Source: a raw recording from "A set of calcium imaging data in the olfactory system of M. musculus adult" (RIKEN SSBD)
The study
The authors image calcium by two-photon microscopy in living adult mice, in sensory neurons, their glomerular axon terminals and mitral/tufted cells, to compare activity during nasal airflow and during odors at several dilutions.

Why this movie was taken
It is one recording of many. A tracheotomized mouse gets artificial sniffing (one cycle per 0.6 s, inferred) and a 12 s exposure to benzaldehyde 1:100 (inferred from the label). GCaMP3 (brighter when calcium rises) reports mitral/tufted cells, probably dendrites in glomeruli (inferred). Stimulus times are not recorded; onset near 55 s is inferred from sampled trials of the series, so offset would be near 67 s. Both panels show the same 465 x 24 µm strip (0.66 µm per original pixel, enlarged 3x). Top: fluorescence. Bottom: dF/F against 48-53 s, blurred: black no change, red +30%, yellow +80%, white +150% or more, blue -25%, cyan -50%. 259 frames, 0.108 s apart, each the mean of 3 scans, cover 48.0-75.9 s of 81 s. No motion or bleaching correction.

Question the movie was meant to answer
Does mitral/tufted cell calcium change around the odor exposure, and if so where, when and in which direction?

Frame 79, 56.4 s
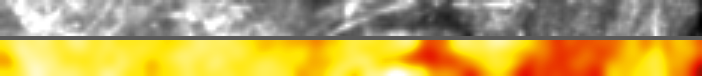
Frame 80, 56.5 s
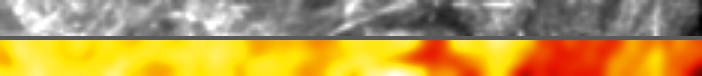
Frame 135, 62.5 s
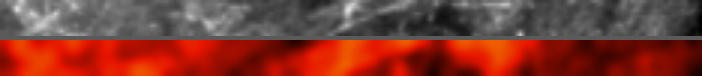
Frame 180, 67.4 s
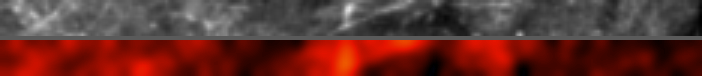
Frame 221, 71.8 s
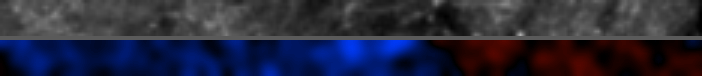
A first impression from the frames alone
An undescribed small focus stays active late in the odor and outlasts its surroundings. Seen: from about 61.5 s a compact spot stays above the surrounding neuropil in nearly every sampled frame (61.5, 63.1, 63.9, 64.7, 66.3, 67.0, 67.4 s), including sniff troughs when tissue just beside it is near baseline. In the kymograph the lower part of the line keeps a stronger and less modulated signal than the upper part, and a weak excess trails to about 68.5-69 s, when the opposite end is already below baseline. Early in the odor it does not stand out. Inference: it could be a different element from the tufts, such as a juxtaglomerular or external tufted cell body or a thick dendrite with slower calcium clearance, or one cell with persistent firing. The notes treat this area only as part of larger domains.

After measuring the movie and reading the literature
Small bulb spot keeps responding while surroundings fade
In one imaged field of a mouse smelling benzaldehyde, a small spot between two odor-processing areas held more of its calcium signal than the tissue around it and pulsed less with each sniff, in all four repeats examined; what the spot is remains unknown.

Tests that would identify the spot, a z-stack, the driver line, another odor and pixels below the strip, are not available. What follows concerns one spot in one field, with one odor and four trials.

The first reader saw a small focus that stays active late in the odor. It is real. A patch of about 17 x 10 um between two brighter domains keeps 49% of its early response late in the odor, against 28% in its ring. Its sniff troughs stay at 0.29 dF/F against 0.12, and early it does not stand out. The same place behaves the same way in the three other trials (late/early 0.46-0.54 vs 0.26-0.30). Among 126 sites it has the lowest sniff modulation, relative to its ring, in 4 of 4 trials, and ranks 1st to 4th for sustained excess. Absolute sniff amplitude differs less (0.059 vs 0.079).

The claim that it outlasts its surroundings is weaker. It returns to baseline after the full ring in 4 of 4 trials, but after the right-hand side in 3 of 4, and normalised decay is no slower than that side in three trials.

Could processing have made it? Frames average three scans and the panels are smoothed, which reduces sniff modulation equally everywhere; gray-panel traces avoid the 4 um blur but not the light display smoothing, and the gray offset was calibrated, not known. Saturation and repeated frames are excluded, and drift is small in trial 4. The patch is dim, but absolute change also exceeds the ring's in all trials. The strip's edge does truncate it.

Slow clearance of the ring's signal fails in all four trials. Ring plus a smoothed odor step fits well (R2 0.980-0.989), better than ring plus the sustained domain at x 305-355 (0.956-0.967), yet that second mixture reproduces the late level and misses only the tail. The subtracted plateau falls, stays flat or rises depending on the weight, so a truly step-like signal is not shown. I favour a local, less adapting M/T component overlaid on adapting neuropil. A soma or thick dendrite is possible; the rim of another unit is about as likely. No cell outline is seen.

The record does not mention it and the paper was not found. The nearest paper opened, PMC4219419, already reports mixed adapting and stable responses to 15 s odors among bulb cell types; PMC8059884 reports tonic and sniff-coupled glomerular signals. What is left is one reproducible local example of known diversity.

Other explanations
1) Rim or process of another glomerular unit, perhaps sharing the slow component of the x 300-430 domain: about 35%. For: touches the edge; similar slow component; ring + that domain reproduces the late level within -0.01 to +0.02 in 4 of 4 trials. Against: that mixture leaves 0.04-0.10 unexplained at 68-69 s, and that domain keeps stronger modulation (0.27-0.35) and dips after odor. These do not exclude an unseen unit below the strip.
2) Only slower calcium clearance: about 8%. Against: low-pass filtering the ring overshoots early (residual about -0.09) and falls short late (+0.08 to +0.10) in 4 of 4; sniff lag about 0-18 ms; offset decay 0.78 +/- 0.06 vs 0.61 +/- 0.05 s in trial 4 but not distinguishable in trials 3, 1 and 5. Slower clearance as a contributor is not excluded.
3) Out-of-focus mixture in a dim gap, or small-baseline inflation as the whole cause: about 8%. Against: absolute late dF exceeds the ring's in 4 of 4 (0.105-0.132 vs 0.075-0.081); baseline and late/early are unrelated (rho -0.20 to 0.10), although some equally dark sites also reach 0.44-0.55.
4) Motion, focus or edge artefact: about 4%.
5) Juxtaglomerular interneuron with off-target indicator: cannot be excluded (overlaps the best explanation).

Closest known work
Nearest: PMC4219419 (opened, passages): two-photon GCaMP imaging of bulb cells with 15 s odors; tufted cells adapt quickly, mitral cells and glomerular interneurons are heterogeneous, some stable or slow to rise and decay. Same: mixed adaptation during a long odor. Differs: identified somata; the passages read do not compare a spot with adjacent sniff-locked neuropil. Left as new: only this one local example under artificial sniffing.
PMC8059884 (opened, passages): adapting, facilitating and tonic glomerular glutamate signals, correlated with M/T calcium; same odor gives coupled or uncoupled glomeruli. Differs: contrast between glomeruli.
PMC6597857 (opened, passages): sister superficial tufted somata differ in inhalation-linked timing under artificial inhalation. Differs: 0.25 Hz inhalation averages, not adaptation through a long odor.
PMC3578271 (opened, passages): ON, OFF and inhibited juxtaglomerular cells, about 80% within 20 um of the glomerular border. Differs: synthetic dyes, mixed cell types.
PMC5890244 (opened, passages): sister M/T cells differ in time course. Differs: spikes, first sniff.

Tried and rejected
Rejected as whole cause: saturation, repeated frames, drift, small baseline, single-pole slow clearance, ring + x 305-355 mixture (fits late, misses the tail). Withdrawn from my first draft: a weight-independent flat plateau (a check shows it depends on the weight), and any claim that the spot outlasts all its surroundings in every trial.

